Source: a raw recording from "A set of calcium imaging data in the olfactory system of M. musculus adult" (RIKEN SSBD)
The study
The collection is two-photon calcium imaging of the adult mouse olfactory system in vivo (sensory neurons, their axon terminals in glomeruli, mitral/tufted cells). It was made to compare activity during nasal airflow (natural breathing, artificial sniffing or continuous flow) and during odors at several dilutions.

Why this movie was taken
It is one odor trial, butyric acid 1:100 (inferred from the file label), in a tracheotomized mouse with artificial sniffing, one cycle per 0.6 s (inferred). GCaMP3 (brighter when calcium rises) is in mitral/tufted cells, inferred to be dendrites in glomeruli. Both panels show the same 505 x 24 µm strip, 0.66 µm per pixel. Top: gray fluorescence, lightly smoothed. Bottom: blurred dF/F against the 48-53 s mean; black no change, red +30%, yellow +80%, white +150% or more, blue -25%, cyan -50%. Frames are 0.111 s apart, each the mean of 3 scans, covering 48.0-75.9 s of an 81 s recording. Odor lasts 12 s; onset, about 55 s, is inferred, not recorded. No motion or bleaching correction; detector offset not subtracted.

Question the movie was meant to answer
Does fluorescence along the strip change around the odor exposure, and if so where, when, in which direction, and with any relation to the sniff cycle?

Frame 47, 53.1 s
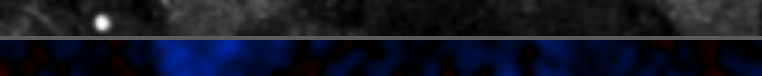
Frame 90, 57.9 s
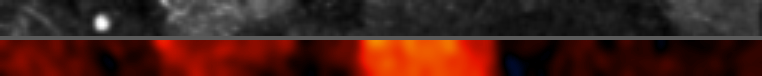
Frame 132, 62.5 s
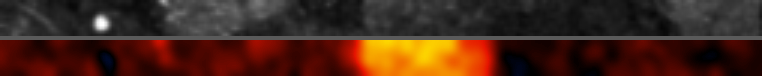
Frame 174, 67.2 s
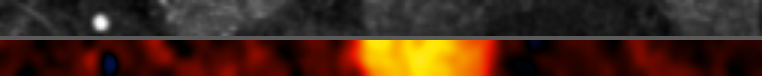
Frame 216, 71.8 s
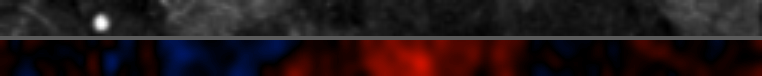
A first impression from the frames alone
Two odor-driven glomeruli run on different sniff phases, with one near its trough as the other peaks. The glomeruli alternate within the sniff cycle. At 62.3 s the odor glomerulus is near +80% while most of the first is at or below its mean. At 62.5 s the odor glomerulus has eased and the first is up. The pattern repeats at 66.9-67.2 s. Earlier notes give a lag of about 0.17 s, repeated in the other trials of this field, and a later shift of the first glomerulus by about 0.1 s relative to its own airflow rhythm. Glomerulus-specific sniff phase is known from other work. The unusual part is that odor seems to move a glomerulus that already has an airflow phase. Candidate causes are a slower odor-driven input replacing fast airflow input, a different place in the nose, or inhibition at each neighbour peak that hides the early part of the pulse. The lag is only 1.5 frames, but it can be averaged over about 20 cycles.

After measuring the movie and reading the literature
Odor delays a smell relay's airflow rhythm
In one field of view of one mouse's smell centre, one relay unit that already pulsed with each artificial sniff pulsed about a tenth of a second later during a butyric acid odor, about a quarter sniff behind a strongly odor-driven neighbour, in four of four trials; the cause is untested, and the title of the dataset's probable source paper announces this kind of behaviour.

Each artificial sniff drives a calcium pulse in the mitral/tufted dendrites of the first glomerulus even when the air carries no odor. The question was whether butyric acid changes the timing of that pulse and puts it out of step with the strongly driven neighbour. It does both, in four of four trials of one field. No recorded airflow, single scans, other dilutions or odor-free trials were available, and the cause cannot be tested here.

During odor the first glomerulus peaks 152-167 ms after its neighbour, and later in 36 of 36 separate two-sniff windows (124-211 ms). The frame interval does not divide the sniff, so the cycle is sampled finely. Fitted rise times are equal. The reader's 'trough as the other peaks' is too strong: they are a quarter cycle apart, though frames at 62.3 and 62.5 s do look that way.

Against its own air-only rhythm the first glomerulus is delayed by 91-112 ms, and by 79-126 ms across clock choices. In 36 of 36 odor windows the delay exceeds every pre-odor window of its trial. Recovery is uncertain: 20 of 20 post-odor windows stay 14-52 ms late at one clock setting, while another setting removes this by construction. The delay is uniform within the glomerulus, survives neuropil subtraction, is not motion, and is opposite to what spilled light would do. Raw gray, linearised gray and dF/F panels agree, as do alternate frames, so display and sampling did not make it.

Summation of airflow input with a later odor input is the leading account, not a shown one. Larger sniff modulation and a mean rise beyond neuropil favour added excitation. Against it, surrounding tissue also rises, and in the main trial the specific rise fades while the delay persists. Inhibition tied to the neighbour remains possible; subtraction exactly in step with the neighbour explains only part of the shift at the strength tried.

The biology is not new. The dataset very probably belongs to Iwata, Kiyonari and Imai 2017, whose title announces mechanosensory-based phase coding of odor identity (citation; not opened). The nearest paper I opened shows odor advancing air-locked putative mitral cells; another shows glomerulus- and odorant-specific latencies in glutamate input. What is left here is one delayed glomerulus and the untested source of its late component.

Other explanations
1. Lateral inhibition removing the early part of each G1 pulse (about 30%, alone or mixed with excitation). For: the added component lags G2 by 130-145 degrees, not far from antiphase; the G1-G2 lag lengthens as the G1 mean falls. Against: subtraction exactly in phase with G2 needs 300 ms; adding back half of G2 still leaves 44-65 ms, though it does remove about half the shift; the G1 mean rises.
2. Optical spill from G2 (under 3%): pulls G1 earlier; removing it raises the shift to 138-153 ms.
3. Motion (under 3%): the bright body moves 0.042 um at most at the sniff rate in x, slow drift 0.25 um or less.
4. Slower rise or saturation (under 5% for the lag): equal rise times, but these come from a two-harmonic fit.
5. Ventilator phase slip or clock error (under 5% for the shift; likely part of the post-odor residual): the dim region moves -36 to +3 ms while G1 moves +79 to +126; that region may carry G2 signal during odor, so it is an imperfect clock. The G1-G2 lag needs no clock.
6. Processing or frame averaging (under 3%): see the alternate-frame and three-panel tests.
7. Scan-time offset: both glomeruli span the same scan lines (inference), negligible.

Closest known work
Nearest opened: PMC7378796 (opened): mouse mitral and tufted cells locked to respiration without odor; odor shifts putative mitral peak time from 269 to 207 ms, tufted cells stay. Same: odor moves the phase of an air-locked neuron. Differs: spikes, an advance; here dendritic calcium, a delay. Left as new against it: a delay in one glomerulus, one field, which a single case cannot make general. PMC6597857 (opened): artificial inhalation, two-photon calcium, diverse mitral/tufted latencies; air and odor timing not compared because air responses were rare. PMC8059884 (opened): glutamate onto mitral/tufted dendrites; latencies differ between glomeruli for one odorant and between odorants in one glomerulus. PMC13116878 (opened): summarises Iwata 2017 on airflow responses in about 50% of glomeruli for sensory axons, 80% for mitral dendrites. Iwata et al. 2017, no PMC id found, not opened: probably the same data and general claim.

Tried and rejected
Antiphase alternation: rejected, about a quarter cycle. Overlapping windows replaced by non-overlapping ones for the count. G1-G2 phase before odor (lag about 0): not meaningful for G2, then dim and probably neuropil. Far-left area during odor (late): not pursued, weak pre-odor oscillation. Right-hand glomerulus: too little sniff modulation. Post-odor G2 phase: weak signal on a decaying baseline. G1 raw mean rise of 20-30% as evidence of its own drive: cut to 13-21% after neuropil was subtracted. One analysis call stopped with a slicing error, rerun in a check.

